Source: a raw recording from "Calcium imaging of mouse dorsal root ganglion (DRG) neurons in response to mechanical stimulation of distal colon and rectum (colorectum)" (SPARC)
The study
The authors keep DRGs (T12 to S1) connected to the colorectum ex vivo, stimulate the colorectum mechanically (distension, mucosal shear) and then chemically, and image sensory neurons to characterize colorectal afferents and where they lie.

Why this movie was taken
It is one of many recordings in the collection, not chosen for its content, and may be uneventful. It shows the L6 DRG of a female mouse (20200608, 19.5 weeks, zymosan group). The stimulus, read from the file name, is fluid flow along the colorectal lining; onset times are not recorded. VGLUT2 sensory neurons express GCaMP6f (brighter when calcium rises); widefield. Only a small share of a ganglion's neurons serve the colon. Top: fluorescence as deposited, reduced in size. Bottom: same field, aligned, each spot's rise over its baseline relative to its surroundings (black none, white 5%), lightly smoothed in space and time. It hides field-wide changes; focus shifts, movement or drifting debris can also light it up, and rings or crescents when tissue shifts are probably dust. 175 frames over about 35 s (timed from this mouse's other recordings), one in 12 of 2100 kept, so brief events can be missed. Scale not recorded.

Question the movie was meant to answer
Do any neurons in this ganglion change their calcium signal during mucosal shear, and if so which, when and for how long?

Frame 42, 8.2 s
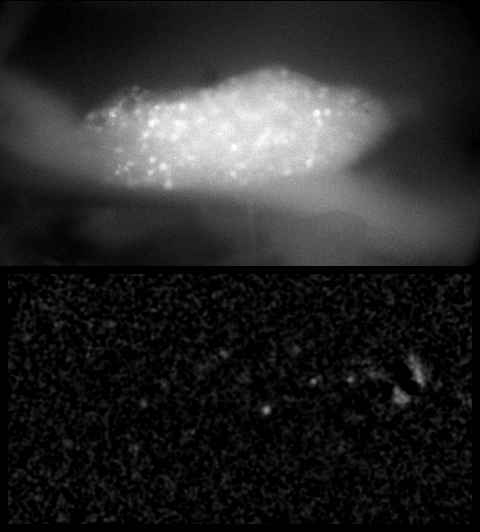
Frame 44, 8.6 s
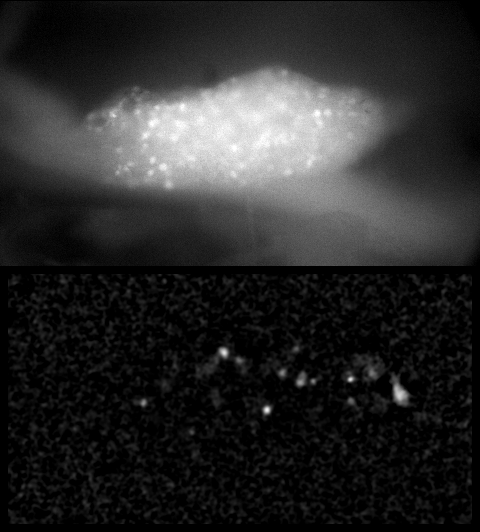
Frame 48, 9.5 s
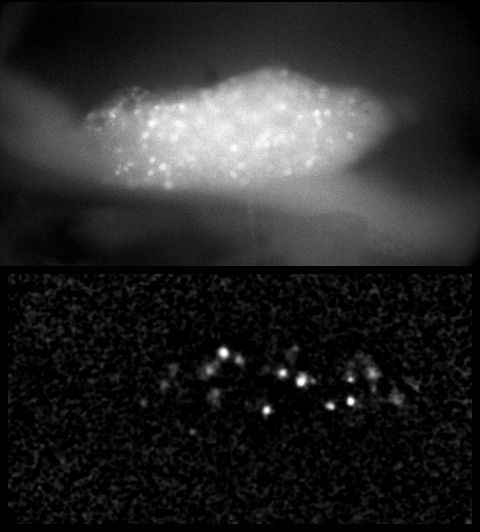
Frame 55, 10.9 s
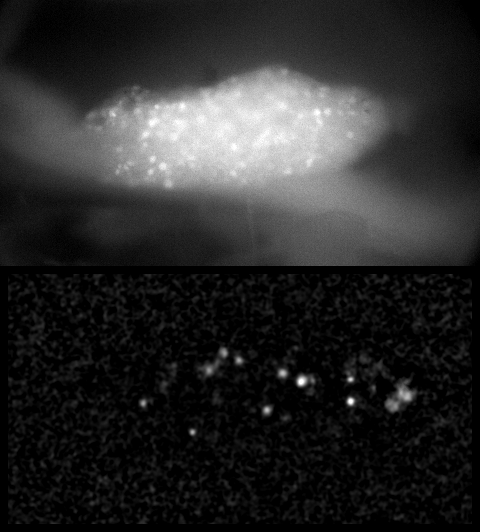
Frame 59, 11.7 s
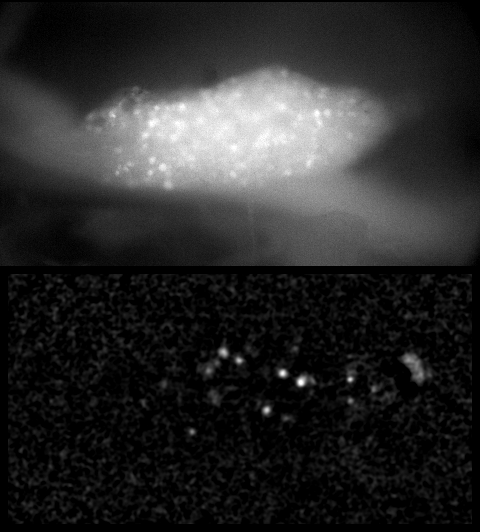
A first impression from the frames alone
A shared offset near 18-19 s: three distant neurons lose calcium together about 10 s after the shared onset. The summary says neurons started together but stopped separately. At 17.9 s these three somata are all clearly raised, two of them strongly. By 18.9 s the two tip-ward ones are near baseline and the convex-margin neuron has dropped sharply. The pair between crest and cluster and the diffuse spot beside the crest do not fall to baseline with them. A joint fall within about one clearance time suggests that a common drive ended, so the stimulus may have run from about 8 to 18 s. Neurons that stopped earlier would then be the adapting ones, and those continuing would be showing after-discharge. The 10 s epoch is an inference, because no flow timing is recorded.

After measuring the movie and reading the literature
Three cells stop together; cause not shown
Three gut-connected nerve cells began to dim within about 0.6 s of each other, roughly 10 s after activity began, but such clusters arise easily by chance among a dozen cells, only two of the three stopped together in the second flow recording, and nothing available shows when the flow ended.

The test that would settle this claim, a valve record or the full 2100 frames, was not available, so the stimulus epoch proposed by the first reader stays unproven.

What is seen holds. The three named sensory neurons, 3 of 3, begin their decline at 17.7, 17.9 and 18.3 s in the deposited fluorescence. There is no shift, focus or brightness step, and bright spots elsewhere are flat. This is loss of calcium in individual cells, about 10 s after the onset near 8 s.

What it means is open. Fitted alike, eight of twelve cells end between 9.7 and 14.7 s and four between 17.3 and 18.3 s. The fourth late one is (282,107), which the first reader had set apart, and its bend is weak. If endings were random, a cluster of three this tight would arise in 54-89% of cases and of four in 28-71%, so clustering alone shows little. Two sites also brighten while the others fall, and the tip-ward cell is simply finishing one of several bursts.

Several measurements go against a purely chance reading. The share of active cells falling reaches 5 of 10 at 18.3 s and 5 of 7 at 19.5 s, although the second count includes tails of the same decays. At the end of pressure steps in this ganglion, 8 of 8 steps give 6/10 to 11/14, so the separation is modest. In the other shear recording the convex-margin and between cells again begin to fall together, at 13.7 s, while the tip-ward one fell at 9.7 s. Any pair matching that closely by chance has a probability of about 0.12. So 0 of 1 other shear movies repeat the triple, but a pair repeats in it.

Tissue movement offers an indirect stimulus trace. The ganglion jitters at 8-12.5 s, settles by about 14.4 s, and is still at 17-19 s. That argues against flow stopping at 18 s, but not strongly: in the other shear movie jitter lasts about 7 s, so it is not a fixed measure of flow, and steady flow might not move the ganglion.

I put chance overlap at about 60%, flow ending near 18 s at about 20%, a local gut event or shared field at about 17%, and an artefact at about 3%. The labels "adapting" and "after-discharging" rest on a flow time nobody recorded. The nearest paper I opened, PMC6513768, classifies colorectal afferents by shear and distension; in the passages read neither it nor PMC7991386 compares offsets between cells. What is left as new is a question about a recurring pair, from one ganglion and two recordings.

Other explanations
(1) Flow ended at about 18 s: about 20%. For: the sharp between-soma fall resembles its falls at distension step ends, plus the points against chance above. Against: tissue jitter runs 8-12.5 s and relaxes by about 14.4 s, with nothing at 17-19 s; 2 sites rise; no three-cell repeat. The motion evidence is weak: jitter lasts about 4.5 s here but about 7 s in the other shear movie, so it need not equal flow duration, and steady flow may not move the ganglion.
(2) A gut event (contraction relaxing, draining fluid) or overlapping receptive fields coupling two or three of these afferents: about 17%. For: the pair that repeats. Against: no displacement seen; not testable here.
(3) Focus, illumination, alignment or signal bleed: about 3%. The deposited stack had been shifted by the authors, but there is no shift at 18 s. Bleed between the two tip cells (22 px apart, r 0.57 at 9-17 s) could make two of three less independent; it cannot reach the convex-margin cell about 130 px away. The display panel's smoothing blurs times, but the deposited panel gives the same result. Keeping one frame in 12 limits timing to about 0.2 s.

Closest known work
PMC6513768 (opened in passages), nearest: 791 colorectal afferents, same shear and distension, classes and topology; Fig 3C caption describes responses to shear. Left over here: offset timing between simultaneously imaged cells, which I did not find analysed there.
PMC7991386 (opened in passages): same method and stimulus, 456 neurons; offset timing not treated in passages read.
PMC6288476 (review, seen in search a check, not opened): lead on afferent adaptation only.

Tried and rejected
Rejected: an optical step. Dark speck as motion marker: failed, stack already aligned; border padding and residual shift used instead. Withdrawn from my first draft: that the three cells end at clearly different times in the other shear movie (two end together); that only 3 of 10 fall as against half or more at distension ends (the count reaches 5/10 and 5/7); that flow lasted about 4-6 s (jitter length differs between the two shear movies). Not possible: full-rate fit over 2100 frames, pump log.

